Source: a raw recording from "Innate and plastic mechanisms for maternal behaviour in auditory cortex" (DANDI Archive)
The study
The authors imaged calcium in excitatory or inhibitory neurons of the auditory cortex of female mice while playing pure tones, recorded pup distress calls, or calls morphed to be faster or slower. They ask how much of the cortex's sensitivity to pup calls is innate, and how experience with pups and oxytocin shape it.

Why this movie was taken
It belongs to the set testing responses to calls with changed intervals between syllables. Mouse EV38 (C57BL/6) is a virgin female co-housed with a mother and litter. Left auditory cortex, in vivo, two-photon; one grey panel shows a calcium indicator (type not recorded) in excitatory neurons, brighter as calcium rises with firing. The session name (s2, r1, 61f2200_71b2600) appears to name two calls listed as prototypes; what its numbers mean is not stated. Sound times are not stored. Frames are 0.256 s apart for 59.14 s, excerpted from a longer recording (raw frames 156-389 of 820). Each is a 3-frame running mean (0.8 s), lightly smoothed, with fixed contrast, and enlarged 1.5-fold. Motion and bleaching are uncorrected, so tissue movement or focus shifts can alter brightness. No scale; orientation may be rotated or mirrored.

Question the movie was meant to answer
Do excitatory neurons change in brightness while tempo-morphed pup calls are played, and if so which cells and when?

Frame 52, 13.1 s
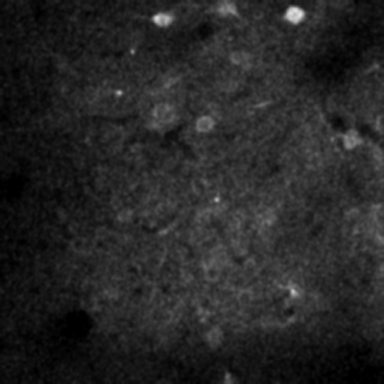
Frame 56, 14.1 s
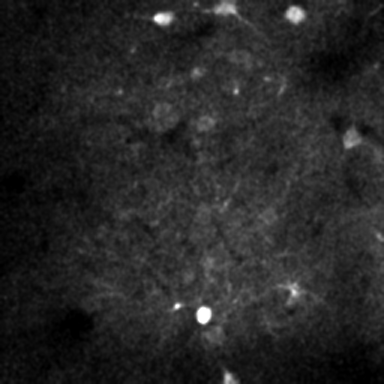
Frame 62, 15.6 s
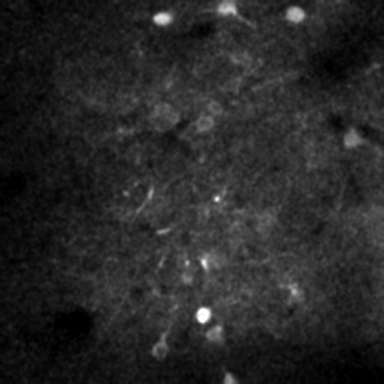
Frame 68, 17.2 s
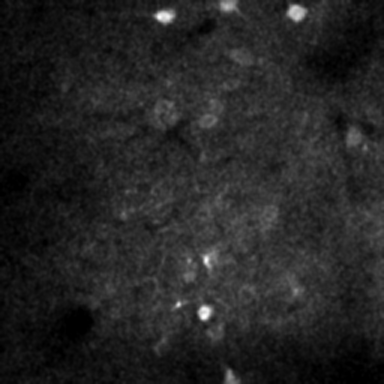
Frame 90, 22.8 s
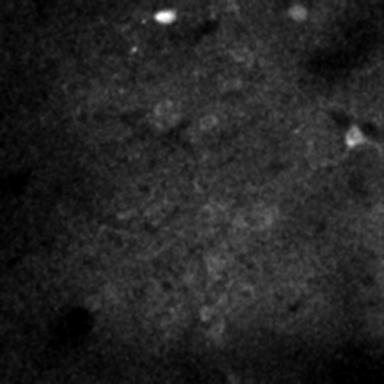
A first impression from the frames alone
The same constellation of separate thin processes lights up twice, about 20 s apart. Seen: at 11.8 s a mid-tissue punctum, two short rods and the branching process with its curved fibre are bright together. At 31.5-32.0 s the same four elements reappear at matching places, then fade or change. Parts of the set are also visible at 10.0 and 15.6 s. The notes treat these structures one at a time. Inference: they may be branches of one neuron whose soma is out of plane, lit by back-propagating spikes or a dendritic event, or several fibres sharing an input. A recurring depth excursion to the same plane is the main rival, since thin fibres are the most depth-sensitive structures.

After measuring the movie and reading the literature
Three separate bright specks behave like one neuron
A bright dot and two short rods, separated by dark tissue, brighten together repeatedly within a minute, as expected if they are pieces of one nerve cell crossing the imaged slice, while the branching structure said to belong with them mostly keeps its own time.

The deciding test, following the fibres in a z-stack, cannot be run, so what joins these structures is inferred, not seen.

Neurons spread through three dimensions, but a two-photon movie shows one thin slice. One neuron can therefore appear as scattered dots and rods that brighten together. The first reader proposed this for a dot, two short rods, and a branching process with a curved fibre beside a dark gap.

All four are indeed bright at 11.8 s and at 31.5-32.0 s. But the count and the grouping need changing. The dot rises seven times in the minute. At times set by the dot alone, rod 1 rises clearly in 5 of 7, rod 2 in 6 of 7, both in 4 and at least one in all seven; by eye faint rods are present in the rest. Correlations with the dot are 0.94 and 0.86, beyond every circular shift and unchanged in non-overlapping samples. Searched across the whole field, chance reaches 0.89, so rod 1 stands alone and rod 2 counts because the reader named it in advance. Coupling survives removal of the two named episodes and of activity shared with 58 other structures.

The knob rises in only 2 of 7 events and falls in 4. The curved fibre has its own events at frames 141 and 207, and the star-like branches at 53 and 138 are yet another process overlapping the knob in projection. The constellation is a trio plus neighbours.

The main rival, a depth shift, has some support: modest lateral motion correlates with the dot, explains about a third of its variance, and static tissue differs slightly more than chance between event and flanking frames. But quiet frames with similar displacement show a dim dot, the coupling persists after regression, and pooled event frames match a second recording of this plane as well as quiet frames do. There, in rec_15980573, all three are silent while neighbours fire.

Averaging to 0.8 s could hide short lags; it does not create the correlation. Optical sectioning does create the separation into pieces, and thick sections could overlay unrelated fibres, as at the knob. The excerpt covers 234 of 820 raw frames.

I put one neuron for the trio at about 80%. Spike type, compartment and any link to sound are untested. The result is ordinary: PMC12121936 already describes disconnected pieces of one neuron and groups them by zero-lag correlation, and traced branches in mouse auditory cortex behave similarly. Its use is as a caution to merge such pieces before counting responsive cells.

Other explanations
1. Separate neurons or axons with shared input: about 16% (for at least one of the three). For: several cells are active in the same period (soma at 215,333 r=0.62; knob 0.73). Against: those match 1-2 of 7 events, and the trio's coupling survives population regression.
2. Recurring depth or lateral shift: about 4%. For: punctum correlates with lateral displacement (dx 0.53, dy -0.42), motion terms explain 36% of its variance, and static tissue differs slightly more between event and flanking frames than its shifted null (2.07 vs 95th percentile 2.04). Single-frame template match was low at 126 and 134 (4th and 6th percentile). Against: quiet frames with similar shift and contrast show punctum -1 to 12 versus 46-129; r=0.92 and 0.82 after regression; pooled event frames match the silent 573 template as well as quiet frames do (0.889 vs 0.872-0.902). These indices are indirect; no z-stack calibrates them.
3. All four elements in one neuron (the reader's set): about 5%. Against: knob rises in 2 of 7 events, falls in 4, and has its own peaks.
4. For the knob: a different cell that shared network or sound drive in two events, about 80%; the rest is another compartment of the same cell or a non-neuronal cell beside a vessel. Sound times are not stored, so a sound response is untestable.

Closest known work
Nearest: PMC12121936 (passages opened). It states that branches moving in and out of the imaging plane make one neuron appear as disconnected, far-apart ROIs, and groups them by high zero-phase correlation. Same phenomenon and test; differs in using CA3 axons in CA1 with behaviour-based ground truth. What is left as new is only this one example.
PMC9233502 (passages opened): mouse auditory cortex, tuft branches traced to one L2/3 soma have similar activity (correlation measure about 0.7), with occasional single-branch events. Same area; differs in z-stack tracing, anaesthesia, fear conditioning.
PMC8211867 (passages opened): dendritic or axonal ROIs with r>=0.8 called likely the same neuron; macaque motor cortex.
PMC6664352 (passages opened): review of back-propagating spikes and plateau potentials; warns that without the trunk, global and branch events are confused.
Other hits were not opened.

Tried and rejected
Depth or motion as main cause: rejected, with residual evidence listed under rivals. First component of 'static' pixels correlated 0.65 with the punctum, but its map was dominated by active cells and it follows lateral motion (r about 0.8), so it is a poor depth index. Chance pairing: rejected for rod 1 even field-wide; for rod 2 only as a pre-named element. Running-mean inflation: rejected using non-overlapping samples. Four elements as one unit: rejected. Soma of the trio in view: none in the correlation maps. My first statement that both rods peak in every event used maxima within windows; with fixed times it is 5 of 7 and 6 of 7. Not possible: raw unaveraged frames, the other 586 of 820 raw frames, z-stack, sound times.

